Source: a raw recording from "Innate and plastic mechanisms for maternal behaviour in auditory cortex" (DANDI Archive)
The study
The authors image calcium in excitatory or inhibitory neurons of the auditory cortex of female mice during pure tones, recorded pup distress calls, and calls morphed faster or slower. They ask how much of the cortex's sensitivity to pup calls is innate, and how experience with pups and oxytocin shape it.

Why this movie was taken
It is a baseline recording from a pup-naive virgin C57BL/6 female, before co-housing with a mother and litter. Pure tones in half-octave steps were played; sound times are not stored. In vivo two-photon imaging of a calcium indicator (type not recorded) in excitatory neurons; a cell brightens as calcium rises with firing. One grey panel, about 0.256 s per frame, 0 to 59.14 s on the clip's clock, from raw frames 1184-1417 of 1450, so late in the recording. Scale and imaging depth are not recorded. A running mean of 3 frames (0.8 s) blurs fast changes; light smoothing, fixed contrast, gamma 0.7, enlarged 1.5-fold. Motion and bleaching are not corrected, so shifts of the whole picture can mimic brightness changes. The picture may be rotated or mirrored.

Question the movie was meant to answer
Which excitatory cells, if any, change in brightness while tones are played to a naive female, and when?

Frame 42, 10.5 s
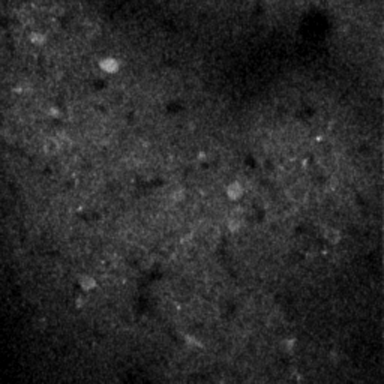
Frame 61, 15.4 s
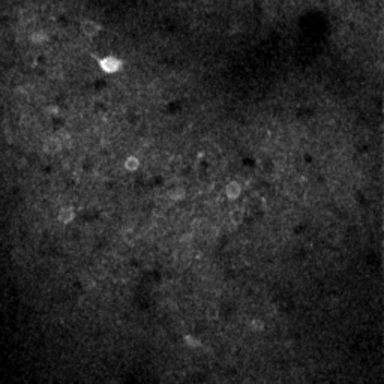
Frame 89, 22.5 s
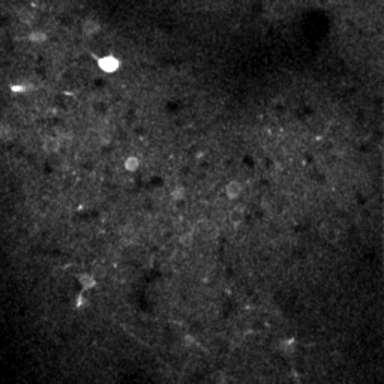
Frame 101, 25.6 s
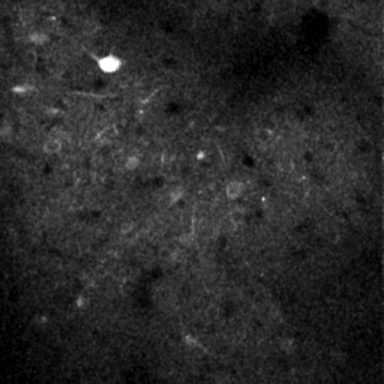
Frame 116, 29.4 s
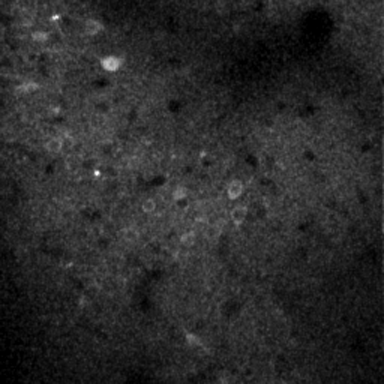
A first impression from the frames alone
The small ring neuron's five bursts all fall near multiples of about 5.1 s. Seen and timed in the notes: this neuron peaks near 9.5, 30.0, 35.1, 40.2 and 55.4-55.6 s and is faint or absent between. The intervals are about 20.5, 5.1, 5.1 and 15.3 s, or close to 4, 1, 1 and 3 units of 5.1 s. Inference: the cell may be time-locked to a regular event, responding on some cycles and silent on others. That event could be a tone train with a fixed onset interval, in which only some tones suit the cell, or an internal rhythm. With sound times missing, this is the clearest possible stimulus clock in the clip. The other recurrent neurons do not obviously share the grid. The pattern was found after the fact among many cells, and five events are few, so chance is a serious rival.

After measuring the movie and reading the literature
Nerve cell flashes betray a hidden tone clock
One nerve cell in a mouse's hearing cortex flashed five times at exact multiples of 5.12 seconds, and recordings from two other mice hearing tones show the same beat, so the flashes are most likely ordinary responses to tones played on a fixed schedule.

What could not be tested comes first: no tone times are stored and the source paper could not be opened, so the identity of the clock is inferred, not read.

The observation is right. The ring neuron peaks at frames 38, 118, 138, 158 and 218 and at no other time. All five intervals from the first event are whole multiples of 20 frames, 5.12 s, and 5 of 5 rises share one phase. Events are large, unsaturated, and present without registration. Random events run through the same search over all cells and periods lock this tightly in 0.4% of simulations. A running mean of three frames widens each event and blurs its onset by about a frame, but cannot create a 20-frame spacing; the excerpt limits the evidence to 11 cycles.

One cell in one minute would still be thin, and the rest of this movie does not help: pooled onsets, locked-cell counts and whole-field brightness all miss significance here. The support comes from other mice. In NV21, 9 of 20 testable ROIs are locked to 20 frames, against 2.5 expected (P = 0.007). Whole-field brightness, compared across all periods from 12 to 44 frames, is best at 20 in NV21 and in NV58 (both P < 0.0002), and rises within one frame of the ring cell's raw phase. Onset counts in NV21 are weaker evidence, since 17 and 19 frames do about as well, and NV58 has no locked single cell. The third other tone movie, EV27, does not show the clock, and neither of the two pup-call movies does. So the beat is seen in 2 of 3 other tone movies and 0 of 2 pup-call movies.

The best account is one tone every 20 frames. In NV21, 12 tone cells respond and fall silent on the same cycles (P < 0.0002), as expected if the tone changes from cycle to cycle; a shared brain state could also do this. For the ring neuron, whether its 6 silent cycles of 11 were unsuitable tones or failed responses is untested. Sound-evoked movement may add to the whole-field rise in NV21, where a slight motion step occurs, but does not explain soma-sized flashes on selected cycles.

Selective tone responses in C57BL/6 auditory cortex, with half-octave tones every 4-6 s, are known (PMC7331716). In the same field during pup calls the ring cell had no event above threshold, too short a sample for a preference. The finding is real and the interpretation supported; biologically it is ordinary. What remains useful is that the lost tone schedule can be estimated from the images.

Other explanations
Chance among many cells: P = 0.004 within the movie, and does not predict the same period and phase in NV21 and NV58; about 1%. Internal 5 s rhythm: would not align with raw-frame multiples of 20 in three mice; about 1%. Acquisition, motion or display artefact every 20 frames: in the main movie the events are soma-sized, on some cycles only, without a matching shift; in NV21 there is a whole-field brightness rise of about 3 grey levels at phases 19-1 and a slight motion step (0.28 px at phase 1, against 0.13-0.26 elsewhere), so a small movement or light component there is not fully excluded, but it varies by cycle (-0.6 to 7.0) and is absent from pup-call movies; about 2%. Startle or other movement evoked by the sound: not excluded as a contributor to whole-field rises, poor for the ring soma. Scanner or shutter noise on the same clock: would recur every cycle, yet 6 of 11 are silent; about 2%. Within the stimulus account: tuned response versus unreliable response; not separable in the ring cell without tone order.

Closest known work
Nearest: PMC7331716 (Bowen 2020, opened at passages): two-photon imaging of A1 in C57BL/6 mice, half-octave tones with 4-6 s interstimulus interval, cells selective for some tones. Same kind of response and similar spacing; differs in lab, AM tones at four levels, and known stimulus times. PMC7269667 (opened at passages): single- and multi-peaked tone tuning and trial reliability in mouse and ferret; faster presentation (0.65 Hz in mice). PMC12685297 (opened at passages): says repeats of one tone activate differing ensembles, which would also give skipped cycles; 2 s intervals. PMC8387235 (opened at passages): later paper citing the source; tones at 0.5-1 Hz for electrophysiology. What is left as new is only the recovery of the trial period from these files.

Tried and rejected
Against or neutral: NV77 pooled onsets at 20 frames P = 0.19; population-rise autocorrelation without a 20-frame peak; NV77 max-over-phase enrichment at 20 frames P = 0.325; locked-cell count 1 against 0.86 expected, P = 0.55; NV77 whole field P = 0.087, 20 frames only third best. NV21 pooled onsets at 20 frames gave P = 0.037 (nR2) and P = 0.028 with maximum over phase, where 17 and 19 frames did as well (P = 0.029, 0.020); the earlier P = 0.0016 (72 of 222 onsets against 33.2) used a window chosen after the phase histogram was seen and is exploratory. NV58 onsets P = 0.51, EV27 P = 0.44, EV84 P = 0.17, NV77 pup calls P = 0.14; no cell in NV58, EV27 or EV84 passed. EV27 whole field P = 0.066 with its rise at phase 17. Pup-call NV77 has one spot at y 225, x 231 with four cycles at phase 6 and 2 locked ROIs against 1.5 expected (P = 0.43): not supported. A control phase in NV77 gave one false four-cycle spot. The brightness test was added last, so it is one of several tests of the clock.

